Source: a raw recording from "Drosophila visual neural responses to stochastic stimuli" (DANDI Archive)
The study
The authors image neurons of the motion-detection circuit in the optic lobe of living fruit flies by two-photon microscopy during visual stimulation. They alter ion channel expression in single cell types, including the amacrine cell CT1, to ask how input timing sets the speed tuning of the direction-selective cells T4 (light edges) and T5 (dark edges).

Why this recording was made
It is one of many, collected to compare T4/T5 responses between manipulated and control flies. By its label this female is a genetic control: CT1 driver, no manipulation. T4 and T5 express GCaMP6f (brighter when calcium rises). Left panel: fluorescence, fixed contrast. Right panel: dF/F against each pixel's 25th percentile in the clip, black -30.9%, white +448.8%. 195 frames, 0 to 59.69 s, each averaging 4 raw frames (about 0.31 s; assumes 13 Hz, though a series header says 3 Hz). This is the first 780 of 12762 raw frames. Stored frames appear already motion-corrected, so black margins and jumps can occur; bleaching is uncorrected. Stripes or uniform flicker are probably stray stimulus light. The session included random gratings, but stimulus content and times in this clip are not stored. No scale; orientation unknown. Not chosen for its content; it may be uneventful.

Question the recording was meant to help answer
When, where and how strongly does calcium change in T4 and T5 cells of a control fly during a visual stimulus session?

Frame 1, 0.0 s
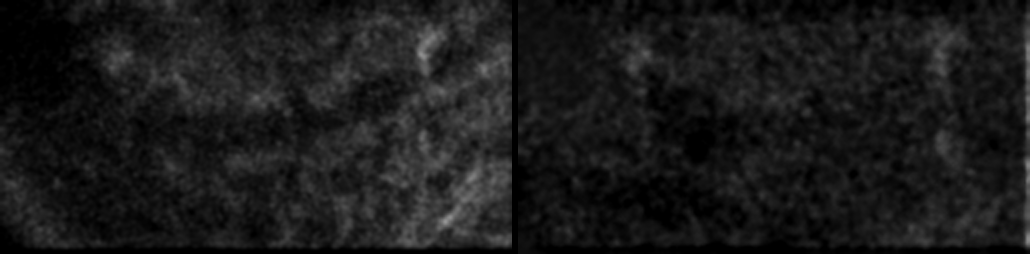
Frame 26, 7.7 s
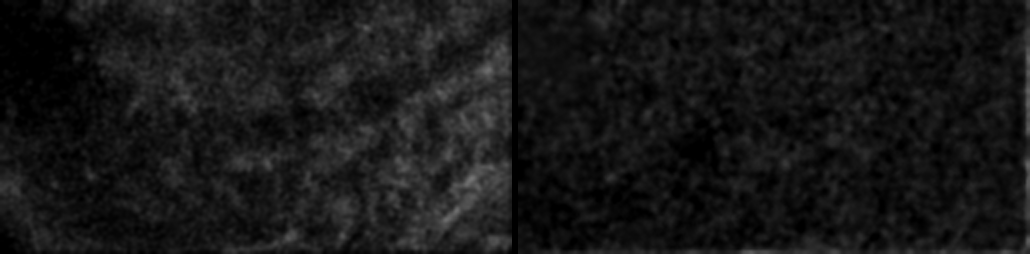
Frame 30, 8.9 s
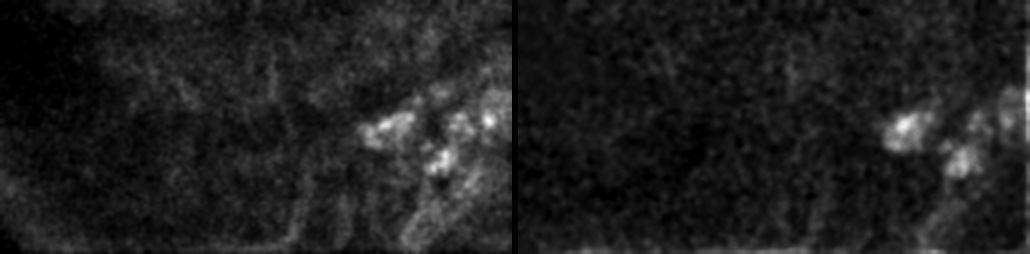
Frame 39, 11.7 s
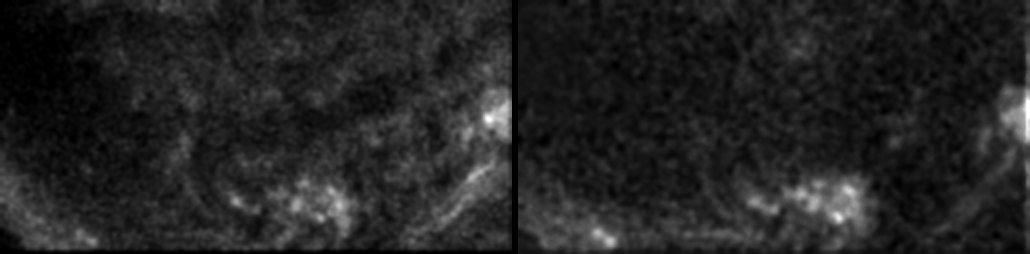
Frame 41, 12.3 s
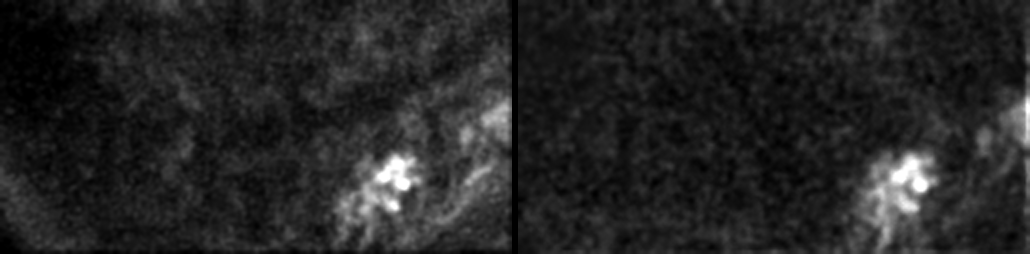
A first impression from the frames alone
A second event may be locked to each bout about 4 s after onset, after or at the end of the waves. Several separate changes noted at different times fall near one phase of the 12.15 s cycle: the branched group switches on at about 0.3 s, the core peaks at 12.3 s, a halo and new spots appear at 24.3 s, the core jumps again at 36.3 s after the wave has left it, and the lone bouton re-brightens from about 48.6 s. The notes give these different explanations. A common event, such as motion stopping, an edge leaving the screen or the background resetting, could trigger them all. In that case the long core plateau would be a response to what follows the motion, not to the motion. The event times come from frames and notes; the shared cause is inference.

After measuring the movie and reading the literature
Late bursts mostly occur during screen sweeps
The late flashes in this fly's motion-sensing cells are real, but three of the five do not come after the motion: they fall while the screen is apparently still changing brightness, in an order shared by six flies, so one event that follows every bout is not supported, although one flash may come just after the motion stops.

Missing first: the stimulus log and full recording are not available, so alignment to motion offset could not be tested directly.

The first reader proposed that late brightenings at 0.3, 12.3, 24.3, 36.3 and 48.6 s are one event locked to the end of each bout of motion.

The brightenings are real. The core jumps at 12.0 and 36.3 s, tissue to its lower left at 11.7 and 24.0 s, and the field-edge bouton at 24.3 and 48.3 s, while the image moves at most 0.7 px.

They are not one event. The first is the first step of the recording. The maps of 24.3 and 48.6 s share little with the core's maps; only 12.3 and 36.3 s match each other well (0.67). Around 48.6 s, 0.02% of the image starts anew, although some tiles show peaks then (11 of 668), mostly re-brightening.

Pixels with little activity show a small light level that ramps and holds, with the same timing in six flies. I infer stray light from edges sweeping a screen; a related study reports that filters prevented such leakage (PMC10522332), so this is not proven. With sweep times taken only from the other movies, 94.9% of main's onset area falls inside sweeps that fill 35% of the time (p 0.011). The same holds at p of 0.022 or less in 4 of 6 flies, but not significantly in other2 (0.095) or other4 (0.134).

How late a burst comes depends on the sweep. In 6 of 6 flies onsets are later in sweeps 1 and 2 (medians 2.9-4.6 s) than in sweeps 3 and 4 (1.1-1.9 s), with no value for other4 in sweep 2. A common offset response should follow every sweep; after sweeps 2 and 4 at most 0.23% of the image starts in any fly. Ordinary edge responses of direction-selective cells explain this; opening edge stimuli are routine (PMC13211874) and T4/T5 edge selectivity is established (PMC5582866). Direction and cell type are untested here.

Evidence against me: the 36.3 s core jump comes about 0.8 s after the independent end of sweep 3, and the core stays bright until about 41.5 s (121 versus 64 units in the earlier hold). Some onsets also follow sweep 1 in other4, other5 and other6 (1.4-3.8%), and 18 of 186 tiles fire twice in sweep 3. So for that one episode the reader's idea that the core answers what follows motion remains possible. It is clear in one of six flies, was not matched after sweep 1, and cannot support an event in each bout. Averaging and excerpting do not create the bursts, but limit each sweep to one showing. Low interest.

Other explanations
1. One common offset event (motion stops, edge exits, background resets) triggers all five changes: about 4%. For: 36.3 s falls 0.8 s after the independent end of sweep 3, and some onsets follow sweep 1 in three other flies. Against: 12.0 and 24.3 s lie inside ramps, 48.6 s inside the falling ramp, 0.3 s at recording start; sites differ; no onsets after sweeps 2 and 4 (0-0.23% and 0%) in any fly.

2. A post-sweep or static-screen response of the core alone at 36.3-41.5 s: about 35% for that episode; compatible with the main explanation for the rest. For: timing, second jump in the same place, plateau in a static hold. Against: one episode in one fly; the core decays within about 3 s after its 12.3 s peak; it also rises in falling ramps (21.5, 44.9 s); no tile in main is above +30 units in both bright holds (0 in the first, 9 of 377 in the second). A late part of the sweep or spontaneous activity is not excluded.

3. Two stimulus elements within sweep 1 (a second step at about 11 s): about 15%, compatible with the main explanation. For: a pause in background light in several movies. Against: screen geometry or scattered fluorescence could do this.

4. Fly motion or registration: about 3% for main; it does inflate other2 and may affect other5.

5. Stray light itself making the bursts: below 2%; it adds a few units, the local changes are 50-110.

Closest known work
Nearest opened: PMC13211874 (passages). T4/T5 recordings always start with full-contrast ON and OFF edges in four directions at 20 deg/s, used to choose regions. Same: an opening stimulus that would give these ramps and waves. Differs: a different study; no late event in the passages read.

PMC10522332 (passages): T4/T5 imaging at 930 nm, 6-13 Hz, regions classed by responses to light versus dark edges. Same: similar settings and edge-based classification. Differs: gratings are studied; it states that filters prevented stimulus light leaking in, whereas a small leak appears present here, which counts mildly against my reading of the ramps.

PMC5582866 (passages): T4/T5 direction selectivity of about 0.8 for ON and OFF edges. Same: explains different cells on different sweeps. Differs: no late event in the passages read.

PMC8371135 (opened, search words not found). PMC5047565 (not opened; abstract): T4/T5 terminals map direction across lobula plate layers.

Left as new: nothing firm; only the single core plateau at 36.3-41.5 s is unexplained.

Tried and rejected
Could not be run: folding the full 12762-frame recording and aligning to the stimulus log (the reader's decisive test). 
Withdrawn: ramp windows partly set by eye (99.9%), replaced by windows from the other movies (94.9%). 
Corrected: the tile count of a check had a 2.5 s dead time, so it could miss second firings and made 48.6 s look empty (0 tiles). Counting peaks without it, tiles with two or more peaks in a sweep are 3 of 134, 1 of 113, 18 of 186, 3 of 139, 0 of 53 (sweeps 1-5); peaks near 12.3, 24.3, 36.3, 48.6 s are 44, 69, 20, 11 of 668; at a looser threshold double-peak tiles rise to 20 of 215, 16 of 189, 49 of 293, 12 of 238, 0 of 91. So double firing is a minority but not absent, and commonest in sweep 3. 
Other: 12.15 s folding gives no clean separate second peak; 24.3 s fits better because sweeps alternate; ramp fits in other2 are spoiled by glitches; core change between dark holds is only 45.9 to 40.6 units.
Data handling: averaging 4 raw frames blurs onsets by about 0.3 s, smoothing is 1 px, and the clip is the first 6% of the recording; none makes separate bursts at seconds' spacing. Excerpting does limit each sweep to one showing, and the 0.3 s 'event' is itself an effect of where the recording starts. The common 12.15 s phase came from selecting events out of frame notes.

